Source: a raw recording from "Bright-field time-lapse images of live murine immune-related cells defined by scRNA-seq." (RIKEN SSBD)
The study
The depositors filmed single live mouse cells in bright field, then isolated each with an automated cell picker and profiled it by single-cell RNA sequencing, which gave its type. One set covers three cell lines (T cell, leukemia, hematopoietic progenitor); the other covers primary blood CD4+ T, CD8+ T and B cells.

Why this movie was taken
It is one recording of many in a collection linking the label-free appearance of live cells to a sequencing-defined type. This cell was assigned to the leukemia line; the lines were imaged as a mixture (inferred from the file name). Single panel, greyscale transmitted light, one focal plane, 20x objective. There is no reporter; brightness is optical contrast and depends on focus. 30 frames, 1 min apart, 0 to 29 min. The field is 32 x 32 µm, enlarged 4x to 0.08 µm per pixel, with fixed contrast and no frames dropped or averaged. The crop appears re-centred on the cell in each frame (inferred), so travel across the dish cannot be read. No treatment, stimulus or control is recorded; medium, temperature and substrate are unknown.

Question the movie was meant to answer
What do the outline, surface and internal texture of this cell look like over 29 min, and do they change? The movie was not selected for any event and may be uneventful.

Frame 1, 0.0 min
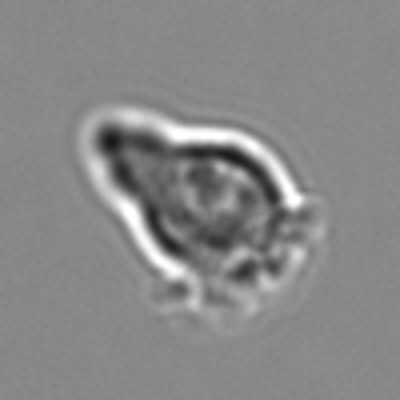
The system is a single mouse leukemia-line cell, a blood-lineage cell whose shape is set mainly by its cortex, the actin-myosin layer beneath the membrane. In other motile leukocytes, Rac-driven branched actin pushes out thin ruffles at the front. Rho signalling and myosin II shape and detach the rear, often a narrow tail called the uropod (PMC2808253), and the nucleus usually sits between the two. The recording asks how outline, surface and interior look over 29 min without a known stimulus, before sequencing assigns the type. With no reporter, contrast comes from refractive index and focus, so molecular activity must be inferred.

The cell starts clearly polarised rather than round, about 20 µm long. One end tapers to a blunt, smooth, optically thick tip, while the opposite margin spreads into thin, low-contrast folds and small lobes that look like ruffling lamella. The smooth, strongly refracting flanks fit a taut cortex around a thick body. The mottled rounded region in that body is probably the nucleus, its darker patches perhaps nucleoli or dense chromatin, although overlying organelles could contribute.

The simplest reading is a migratory cell with its front at the ruffled margin and a uropod behind. One frame cannot show direction, and blebbing could also make an irregular margin. Smooth round bulges would favour that alternative; lifetime would not decide it, since blebs too are drawn back within 1-2 min (PMC4632591).

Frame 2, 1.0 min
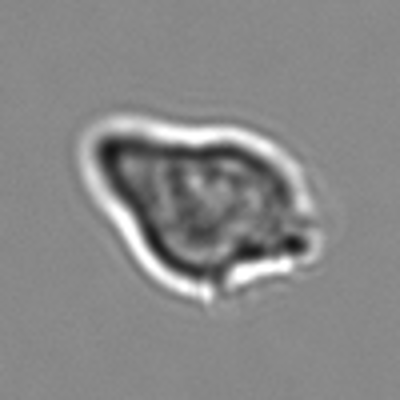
The cell withdraws most of its ruffled margin within a minute while keeping its long axis and creeping about 1.5 µm toward the end that carried it. The low-contrast lobes opposite the tapered end are largely gone. A thicker, sharply refracting edge replaces them, with a notch and one small dense knob left. Probably the branched actin holding up the folds disassembled or was pulled inward by myosin. The crop follows the cell, but against the faint background pattern the folded edge lies roughly 4 µm farther back while the body has barely moved, so the body did not simply flow into the margin. The folds could still have lifted out of focus.

The tapered end persists but has broadened, and its neck is shallower, so cytoplasm has probably redistributed toward it. The mottling in the body has also rearranged, consistent with the nucleus and organelles shifting or turning.

Such rapid loss fits ruffle turnover, though blebs can retract as fast. The small forward step weakly favours the ruffled end as the front.

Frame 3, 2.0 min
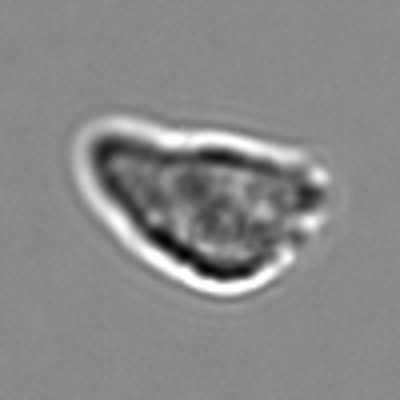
The cell keeps remodelling one end while its opposite end stays smooth and free of protrusions, so its polarity outlasts individual protrusions, and it moves about 4 µm along its axis with the remodelled end leading. The notch on the flank has closed into a smooth, strongly refracting curve. Small knobs and a broken, low-contrast edge now occupy the end facing away from the blunt tip, with the main dense knob about 4 µm along the margin from the earlier one. Either that protrusion slid sideways or it retracted and a new one formed; one-minute sampling cannot tell. Local actin assembly alternating with myosin-driven withdrawal could produce this, and small blebs remain possible.

The opposite flank has flattened where it bulged, yet overall length is little changed, so the cortex and cytoplasm have probably redistributed rather than the whole cell contracting. The internal mottling has changed again, fitting nuclear or organelle movement, although a small focus shift could contribute. The blunt tip has moved forward by about as much as the cell centre, as a trailing rear should.

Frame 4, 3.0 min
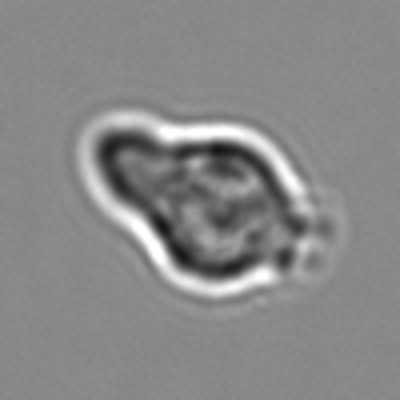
The cell rounds out its body ahead of the neck, giving the two-part form of a leukocyte with a uropod. Both flanks are now concave at the neck, whereas a minute ago one ran almost straight. The neck itself has not narrowed: it stays near 6 µm wide while the body in front widens slightly, to about 11 µm. The waist is therefore more a shoulder, probably cortex draped behind a bulky nucleus or cytoplasm pushed forward into the body, than a tightened ring; a rolling cell could also change the profile.

At the opposite end, faint thin lobes now reach a few micrometres beyond two small dense knobs. The cell centre advances only about 2 µm but the leading tip over 4 µm, so this margin is truly extending again after its earlier withdrawal. Its low contrast fits thin actin-supported folds better than thick blebs, though small blebs remain possible. In other crawling leukocytes such thin sheets also make up the leading pseudopods (PMC5614560). The mottled interior has rearranged again, consistent with the nucleus or organelles shifting.

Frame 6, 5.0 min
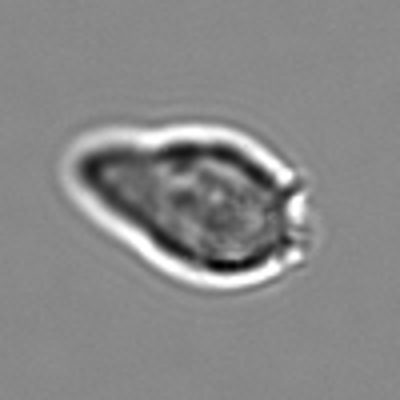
The cell surges forward, covering about 10 µm in two minutes, most of it between 4 and 5 min, with the ruffled end leading and the blunt end following. Its flanks smooth out as it goes: the neck concavities become shallower by 4 min, and by 5 min the blunt end is a narrower cone with only a slight dip on one side. The neck stays between 5 and 6 µm wide while the body narrows from about 11 to 10 µm, so the shoulder has flattened rather than a ring opening; tilting or rolling could contribute.

At the leading end, sharp creases reach back over the body at 4 min, then give way to a short, blunt margin with small knobs and little thin lamella. This fits ruffles folding back and being withdrawn, and argues against purely round blebs.

The tapered end looks smooth inside while mottling fills the body. Uropods in other leukocytes often collect organelles (PMC13503823), so smoothness alone would not mark a rear, but its softer edge suggests it lies partly out of focus, which could hide organelles. That it trails is the better evidence.

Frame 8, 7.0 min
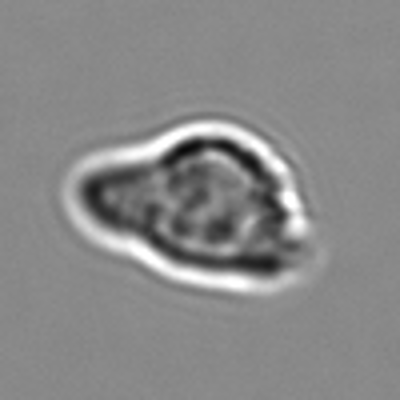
The cell keeps running, about 14 µm in two minutes, while it gathers its leading margin into one corner and spreads it again. At 6 min the scattered knobs have given way to a single compact, dense protrusion, with a sharp crease running back over the body. By 7 min a thin, faint lobe occupies that same corner beside a bumpy edge. This fits a ruffle folding upward and then flattening or being replaced, with actin assembly probably biased to that corner; a bleb would less readily explain the crease.

Both neck flanks are concave again from 6 min, so the waist recurs. The neck is about as wide as before, so the cortex probably drapes behind a stiff nucleus, though myosin could hold it at that width. A rounded region about 7 µm across now shows distinct dark patches, fitting a nucleus with nucleoli or dense chromatin, though focus may have made it clearer.

Faint texture now enters the tapered end. Its tip advances 5 µm and then 9 µm, keeping up with the body, so the smooth end is being pulled along as a rear.

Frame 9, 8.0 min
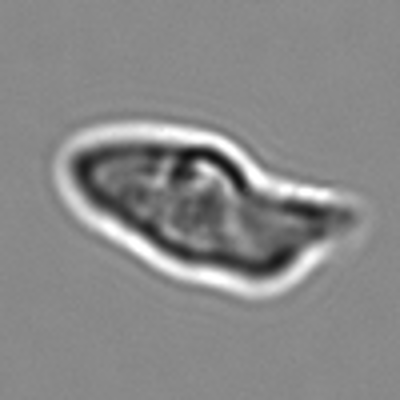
The cell stretches along its long axis, from about 20 to 24 µm, by turning its ruffled margin into one pointed protrusion. The bumpy edge and faint corner lobe have been replaced by a broad-based extension that tapers to a thin, low-contrast tip. The leading tip gains about 8 µm on the dish and the blunt tip only about 4, so the cell lengthens because the front outruns the rear. The extension's interior is smoother than the body, fitting an actin-filled pseudopod that excludes most organelles. Actin assembly has probably focused there, perhaps with pressure from cortical contraction helping; its tapered shape argues against a simple round bleb.

The body has narrowed while the blunt end has widened and filled with more texture, so cytoplasm and organelles have probably been displaced both ways within the cell. The waist has disappeared there, and a new concavity lies at the base of the protrusion instead. The distinct dark patches in the presumed nucleus have blurred and rearranged, through deformation, rotation or a focus shift.

A protrusive, organelle-poor end that leads the cell's displacement is its front, and the smooth end behind is its rear.

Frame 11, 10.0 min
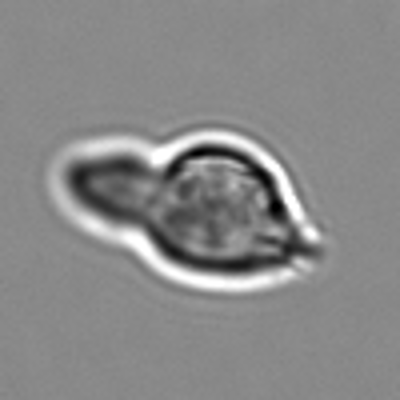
The cell fills its long protrusion with body instead of withdrawing it, then halts. By 9 min the pointed extension has become a thick lobe with fine granular texture and a knobby margin, and one flank is notched. The leading tip gains only about 2 µm while the cell centre and rear advance almost 5 µm, so cytoplasm has flowed into the protrusion, probably pushed by cortical contraction. From 9 to 10 min the cell stays within a micrometre of its place, yet both flanks pinch in and nearly all the mottled content gathers in a round body about 10 µm across.

The pinch lies about 15, 12, then 8 µm from the blunt tip. At first it stays nearly in place on the dish while the rear approaches, as if the body were flowing through a waist. Then it shifts about 3 µm rearward over a stationary cell, so it either travels back or is a separate contraction. At 10 min the neck, about 5 µm wide, is slightly narrower than the blunt end behind it, which a mere shoulder of body would not produce, so active constriction is likelier here.

Dense creases now converge on a short pointed tip, fitting ruffles gathered there, and the blunt end has narrowed and lost texture.

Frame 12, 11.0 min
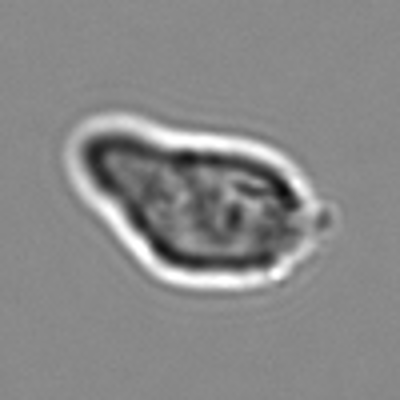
The cell lurches forward about 7-8 µm, relaxes the constriction and merges its two compartments into one wedge-shaped body. The blunt tip advances about 8 µm, more than the leading margin, so the rear is drawn up toward the body; probably tension at the neck eased once the back was pulled in. The deep notches at the neck are now shallow concavities, and mottled texture runs continuously from the body into the tapered end. Overall length, including the new terminal knob, is nearly unchanged.

The remaining concavities lie about 6 µm from the blunt tip, slightly nearer than the pinch did, but they have moved forward on the dish with the cell. A ring fixed to the substrate, with the body flowing through it, is therefore not what finished this step; the cell may also have tilted.

At the opposite end, the creased point has given way to a blunt, low-contrast margin with a small knob about 1 µm across just beyond it, seemingly joined by a faint bridge. This could be a ruffle remnant, a small bleb or a new protrusion. The round mottled body no longer stands out from the region behind it.

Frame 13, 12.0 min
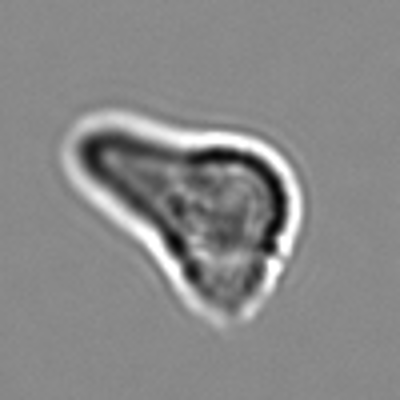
The cell stops travelling and swings its active end to one side: a new tapered protrusion, roughly 5 µm long, now leaves the body about 60-70° off the former long axis. The terminal knob and low-contrast margin at the old front have gone, replaced by a smooth, strongly refracting curve. Probably actin assembly shifted along the margin while the old front contracted into taut cortex. A separate side protrusion could have taken over instead, and one-minute sampling cannot tell. The blunt end turns by only about 10°, and its tip stays within a micrometre of its place, so whole-cell in-plane rotation does not explain the bend.

The protrusion fades toward its tip and is less contrasted than the body, fitting a thin pseudopod better than a round bleb. Indentations at its base may mark cortical tension or leftover folds. Mottled content is concentrated in a rounded region at the bend, probably including the nucleus, and the tapered end is again long and distinct.

In other leukocytes pseudopods become larger and more numerous when the cell changes direction (PMC5614560), so a side protrusion during a halt fits a cell testing a turn; it has not yet moved that way.

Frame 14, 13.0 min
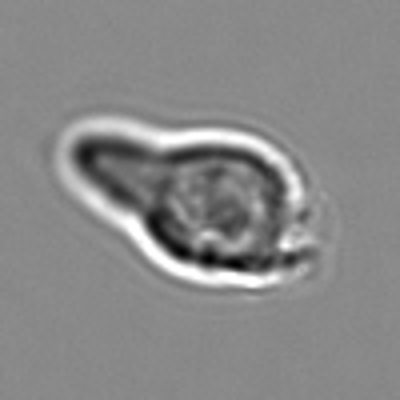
The cell abandons its side protrusion within a minute, without having moved that way, and brings its active end back into line with the blunt end. A smooth, strongly refracting flank replaces the protrusion. A dense process about 3 µm long, with faint thin lobes beside it, now leaves the body roughly opposite the blunt end. The cell centre has shifted only about 1 µm, so the protrusion was withdrawn rather than overtaken by the body. Probably the side pseudopod lost its actin support and was contracted into the body while assembly resumed nearer the old front. It could instead have swept round and collapsed into this crease, and one-minute sampling cannot separate these.

The waist is marked on both flanks about 6-7 µm from the blunt tip, where the neck is about 5 µm wide. Mottled content fills a rounded region about 8 µm across just ahead of it, probably including the nucleus, and the cone behind is nearly smooth. Cortical tension could have pushed contents forward, or the cortex may be draping behind a stiff nucleus. The blunt end's steady position and orientation through this switch support lasting polarity with a changeable front.

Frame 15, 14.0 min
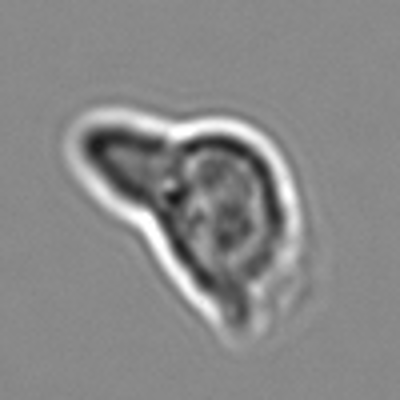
The cell bends again about its waist, turning its active end roughly 50° away from the blunt end's axis, to the same side as at 12 min, so its front reorients repeatedly. The rear stays within a micrometre of its place: the cell is still halted and only its front is moving. A tapered process about 3-4 µm long now leaves the far end of the body, with faint thin lobes on its outer side that fit ruffling lamella. Actin assembly has probably shifted along the margin, while tension along the inside of the bend drew that flank nearly straight and the opposite flank bulged.

The presumed nucleus has gone from nearly round to oval, its long axis now following the new front, as if flow or squeezing deformed it; rotation of the cell could also show a different profile. The waist notch has sharpened, and a compact dense spot about 1.5 µm across stands just behind the nucleus. It could be a granule or vesicle cluster, since in other crawling leukocytes vesicles often collect behind the nucleus (PMC9763939, PMC13503823), or a membrane fold at the bend.

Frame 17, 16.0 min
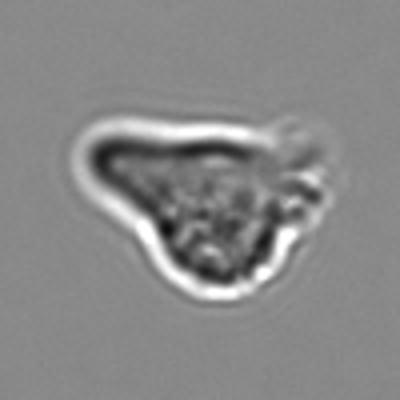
The cell, still parked, sweeps its active margin across the body by roughly 90-100°, crossing the blunt end's axis and reversing the bend of 14 min. By 15 min the pointed process has gone and the body has rounded behind a broad, knobby margin facing away from the blunt end. By 16 min creased folds and faint, fan-like lobes occupy the opposite corner, fitting a ruffling lamella. The intermediate position favours actin assembly migrating along the margin, though separate ruffles could have formed in succession.

The flank that was drawn nearly straight now bulges smoothly and holds mottled content, while the opposite flank has straightened. Cortical tension has probably redistributed, pushing cytoplasm toward the side the front left; rolling could contribute. The oval nuclear outline is no longer distinct, so I cannot say the nucleus realigned with this new front. The dense spot may persist beside the remaining concavity, but could now be a cortical fold. The blunt tip shifts by only about 1 µm and turns by less than 10°, so a stationary, stable rear holds while the front searches.

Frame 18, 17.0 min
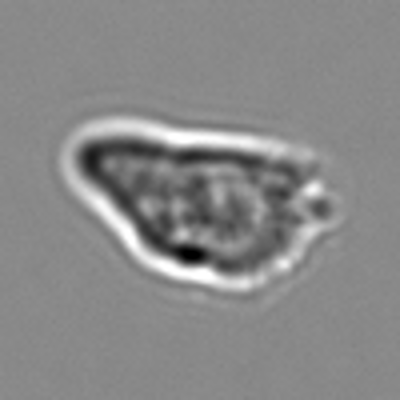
The cell unbends and lengthens slightly, from about 19 to 21 µm, as its side bulge flattens and body and tapered end merge into one wedge; it creeps forward only about 1.5 µm. The concavity on the bulging flank has nearly gone, leaving only a shallow dip opposite. Cortical tension probably eased there and let cytoplasm spread along the axis, with texture now reaching into the tapered end; rolling could also hide a bulge.

The faint fan-like lobes have given way to a compact knob at the far end, with an oblique, bumpy margin beside it. This fits ruffles folding back and gathering, though a small bleb is possible. A rounded region about 7 µm across is again outlined, probably the nucleus, with a less textured, perhaps actin-rich crescent ahead of it.

A dense spot is larger and darker, about 3 µm farther from the blunt tip than at 14 min. It may be the earlier spot carried forward or a new one. It no longer sits in the bend, which weakens the bend-fold reading, but a small kink beside it leaves a cortical fold possible.

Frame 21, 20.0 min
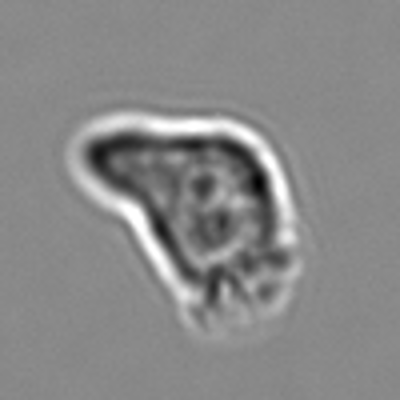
The cell makes one forward step and then turns its front again, by roughly 60° from the blunt end's axis. Between 18 and 19 min it advances about 4.5 µm along its axis, ending a near-standstill; in the next minute it moves less than 2 µm while the front swings. By 18 min the body has rounded behind a short, creased, knobby process; by 19 min faint lobes sit at both corners of the front. By 20 min one side has been replaced by smooth flank, while the other has become a fan about 9 µm wide. Actin assembly probably won out at one corner while the other was withdrawn, though one ruffle could have swept across. The fan's thinness and V-shaped crease fit ruffling lamella better than blebbing.

The inner flank now folds in sharply beside the blunt end, which keeps its orientation. An oval about 6 by 8 µm, probably the nucleus with two dark nucleoli or chromatin masses, lies along the new front's direction, as at 14 min; flow or squeezing may align it.

The dense spot at 17 min vanished within a minute, so a cortical fold or focus effect now looks likelier than a carried granule; a different dark patch marks the outer flank.

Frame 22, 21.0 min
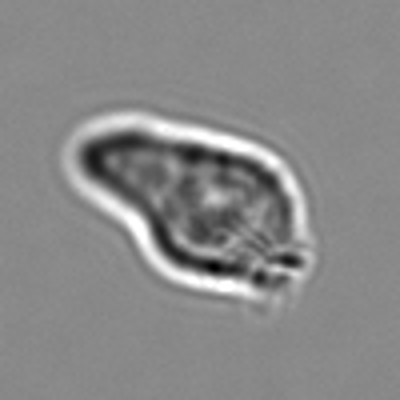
The cell gathers its broad fan into a tight, creased corner and swings its front partway back, by roughly 30°, toward the blunt end's axis. The thin lamella about 9 µm wide has shrunk to dense folds about 5 µm across, with only faint lobes beyond. Fine parallel ridges run back over the body, fitting ruffled membrane folded onto the upper surface and drawn inward, probably as actin support was lost and myosin pulled; some ridges may be diffraction fringes from overlapping folds.

The inner flank, nearly straight a minute ago, now bulges ahead of a clear neck concavity, while the outer flank has flattened. Cytoplasm has probably filled the side the fan left, as at 16 min, though rolling could contribute.

The two-spotted nuclear oval has dissolved into mottling, so its alignment with this front cannot be tested. The outer-flank dark patch is gone and others mark both flanks, so these look more like changing cortical curvature or folds than lasting granules.

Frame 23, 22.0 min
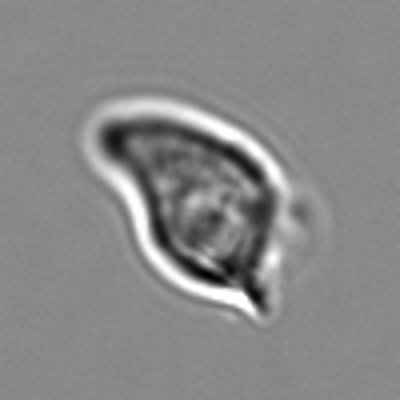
The cell divides its active end between two sites: a single dense spike stands at one corner while a faint new lobe appears across the front. The spike, about 3-4 µm long and continuous with a dark crease in the body, fits ruffles collapsed and bundled by actin or pulled tight by myosin. It points some 5 µm along the margin from where the creased corner stood at 21 min, so the corner either slid there as it collapsed or was replaced. The lobe, reaching about 3-4 µm beyond the body near the outer flank, lies close to the corner's former place and is probably lamella lifted out of focus, though its rounded outline also allows a bleb. The taut, nearly straight margin between them suggests separate protrusions rather than one ruffle sweeping across.

The outer flank has become a smooth convex curve, and the inner concavity is gentler, so body and blunt end merge into a wedge. The blunt end has itself turned by about 10° toward the spike while the cell centre moved only 1-2 µm: the rear is starting to follow. The dark flank patches are gone again, further favouring folds over granules. Mottling with dark spots persists mid-body, probably over the nucleus, but without a clear outline.

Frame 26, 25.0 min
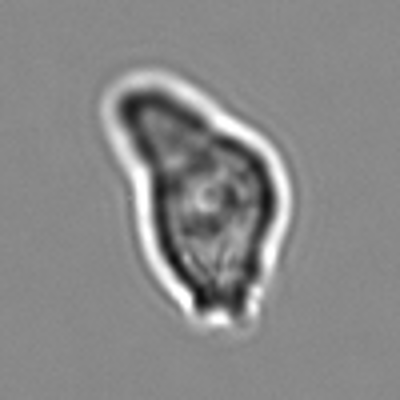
The cell gathers its two active sites into one narrow snout and turns to travel along it. The spike and the other protruding corner stay about 6-7 µm apart at 23 min, when a branching crease crosses the body, as if ruffles had folded onto its upper surface. By 24 min two processes, one faint and one dense, stand only about 4-5 µm apart. Now both corners lie about 3 µm apart on one blunt snout, with fine ridges converging on it. Myosin has probably cinched the margin between them, supporting separate protrusions that converge, though new ones could have replaced them.

The cell moves about 3 µm, pauses, then moves 4.5 µm, on a heading some 45-50° away from its earlier path and close to the direction of the snout. The blunt end swings about 15° in the same sense as the front. The rear is therefore following a real turn rather than swivelling passively.

The waist is back on both flanks, with mottled, probably nucleus-containing body just ahead and a smoother cone behind, again fitting neck tension or cortex draped behind a stiff nucleus.

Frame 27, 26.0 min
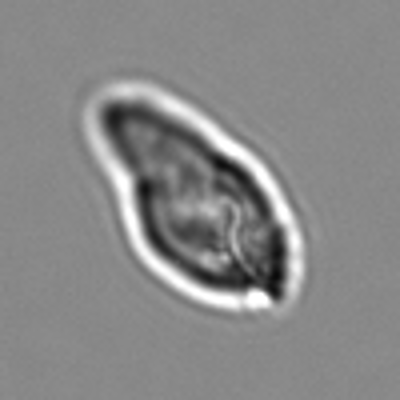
The cell sets off again, advancing about 8 µm along its axis, and straightens: its front swings roughly 40° back into line with the blunt end, which keeps nearly the same orientation. The narrow snout is gone. A dense, nearly straight margin about 5 µm wide now caps the body, and the flank on the side the snout left bulges smoothly. Actin assembly has probably shifted along the margin while cytoplasm filled in behind it, as in earlier swings, but now the whole cell is carried along. The cinched front did not last, whether the snout spread or was replaced.

A sharp, sinuous ridge about 7 µm long runs from the front corner back over the body, with finely textured material between it and the new margin. This fits the free edge of a ruffle folded onto the upper surface, although a buckle in slackened membrane would look similar.

The neck is shallower on one flank but still notched on the other, so tension there has probably eased unevenly. Dark mottling persists mid-body, probably over the nucleus, without a clear nuclear outline.

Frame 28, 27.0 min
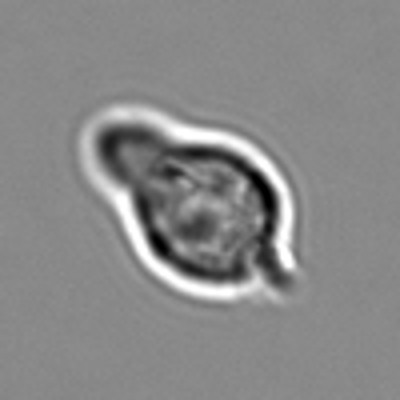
The cell makes its fastest move, about 10 µm in a minute, and arrives as a compact body with one narrow process at the front. The blunt tip advances about 11 µm, more than the leading tip, so the cell shortens by pulling in its rear. The body rounds to about 10 µm across, both neck flanks are concave, and the blunt end becomes a short, nearly smooth cone. Myosin has probably tightened the rear cortex, pushing cytoplasm and organelles ahead of the waist; rolling could shorten the profile too.

The straight front margin and its sinuous ridge have gone. A dense process about 4 µm long and 1.5 µm wide now leaves the same corner, like the 22 min spike. Ruffles probably collapsed into it as the margin withdrew, or it is a new protrusion. It leads the cell and has moved on with it, so it is not a tether holding an old adhesion. The ridge's loss within a minute fits a transient fold or buckle without distinguishing them.

The blunt end turns roughly 10°, again showing that its orientation drifts. A broad dark patch persists mid-body, probably over the nucleus, while a new compact dense spot at the neck, with a fine ridge beside it, could be a granule or a constriction fold.

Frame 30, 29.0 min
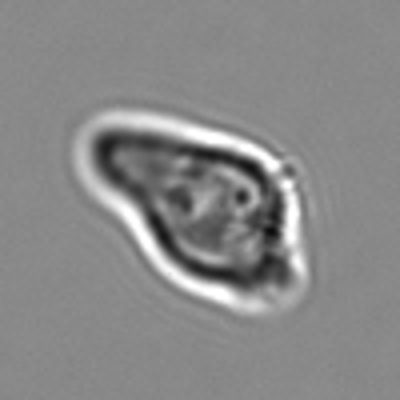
The cell keeps advancing, about 11 µm in two minutes, while it spreads from a compact body into a wedge and rebuilds a broad front. By 28 min the waist is shallower and the spike has shrunk to a small knob beside a scalloped margin, so it was a brief process. By 29 min a bumpy margin about 8-9 µm wide runs between a knob about 1 µm across and a thicker lobe at the former spike's corner. Probably cytoplasm spread along the axis as neck tension eased, and actin assembly resumed across the front. The knob could be a small bleb or a ruffle remnant.

Paired arcs about 7 µm apart now bound a region probably containing the nucleus. A sharp, round spot near its front edge could be a nucleolus or an overlying vesicle, newly in focus. The neck spot of 27 min is gone; a dark patch near the other flank at 28 min may be the one now farther inside.

Over 29 min the cell kept one smooth end opposite a continually remodelled one and ended about 93 µm from where it began, the remodelled end leading. The smooth end is its rear and the ruffling end its front.

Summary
This single leukemia-line cell crawled about 93 µm in 29 min with its ruffling end leading and one smooth, blunt end trailing. The crop follows it, but the faint background pattern sliding past reveals its path. It ran about 42 µm in the first 10 min, up to 8 µm/min, and stepped again by 11 min. It then nearly stopped, covering about 3 µm from 11 to 18 min, while its front bent aside at 12 min, realigned at 13, bent again at 14 and swung across the axis by 16. After a step at 19 min and another bend at 20, it split its front at 22, turned, and moved along a narrow snout by 25. It then ran about 33 µm in the last 5 min, up to 10 µm/min. At 8 min a pointed protrusion stretched it from about 20 to 24 µm, and by 9 min body had flowed into it. Probably branched actin extends the front while myosin withdraws folds and pulls in the rear; with no reporter, both are inferred. The pattern is that of a migratory leukocyte with a lasting rear and a searching front.

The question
The movie answers this clearly for outline and partly for surface and interior. The outline is an elongated wedge or pear, always polarised, that repeatedly bends, pinches and relaxes (7, 10, 29 min). The surface is smooth along the flanks and blunt end, but carries lobes, creases and knobs at the front that often change within a minute (0, 13, 21 min). The interior is mottled, usually densest mid-body, with a rounded region about 7-8 µm across that is probably the nucleus (7, 13, 29 min). Its apparent texture changes constantly, but one focal plane cannot separate organelle movement from rolling or defocus. No division or death was seen.

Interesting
1. The cell ran, paused, and ran again, and its widest front swings came mostly during the pause, while the rear hardly moved. Pseudopods are also larger and more numerous when neutrophil-like cells turn (PMC5614560), so the pause may be a search for direction. The path is firm: a round cell of the same line on another plate shifted under 1.5 µm by the same measure. Stage drift is not formally excluded but would not explain travel that followed the cell's own axis. The cause of the pause is a guess. Uncropped fields with F-actin and myosin reporters would test it.

2. A waist re-formed every few minutes, usually behind the rounded body, but the neck stayed about 5-6.5 µm wide throughout. Only at 10 min was it clearly, if slightly, narrower than the end behind it. This favours cortex draped behind a bulky nucleus most of the time, with one probable true constriction; waist depth did not track speed. A myosin reporter with a nuclear dye, plus mild myosin inhibition, would separate these.

3. The presumed nucleus looked oval along the new front at 14 and 20 min, suggesting flow or squeezing aligns it. Confidence is low: two instances, with the outline often lost. Three-dimensional imaging with a DNA dye would test it and reveal rolling.

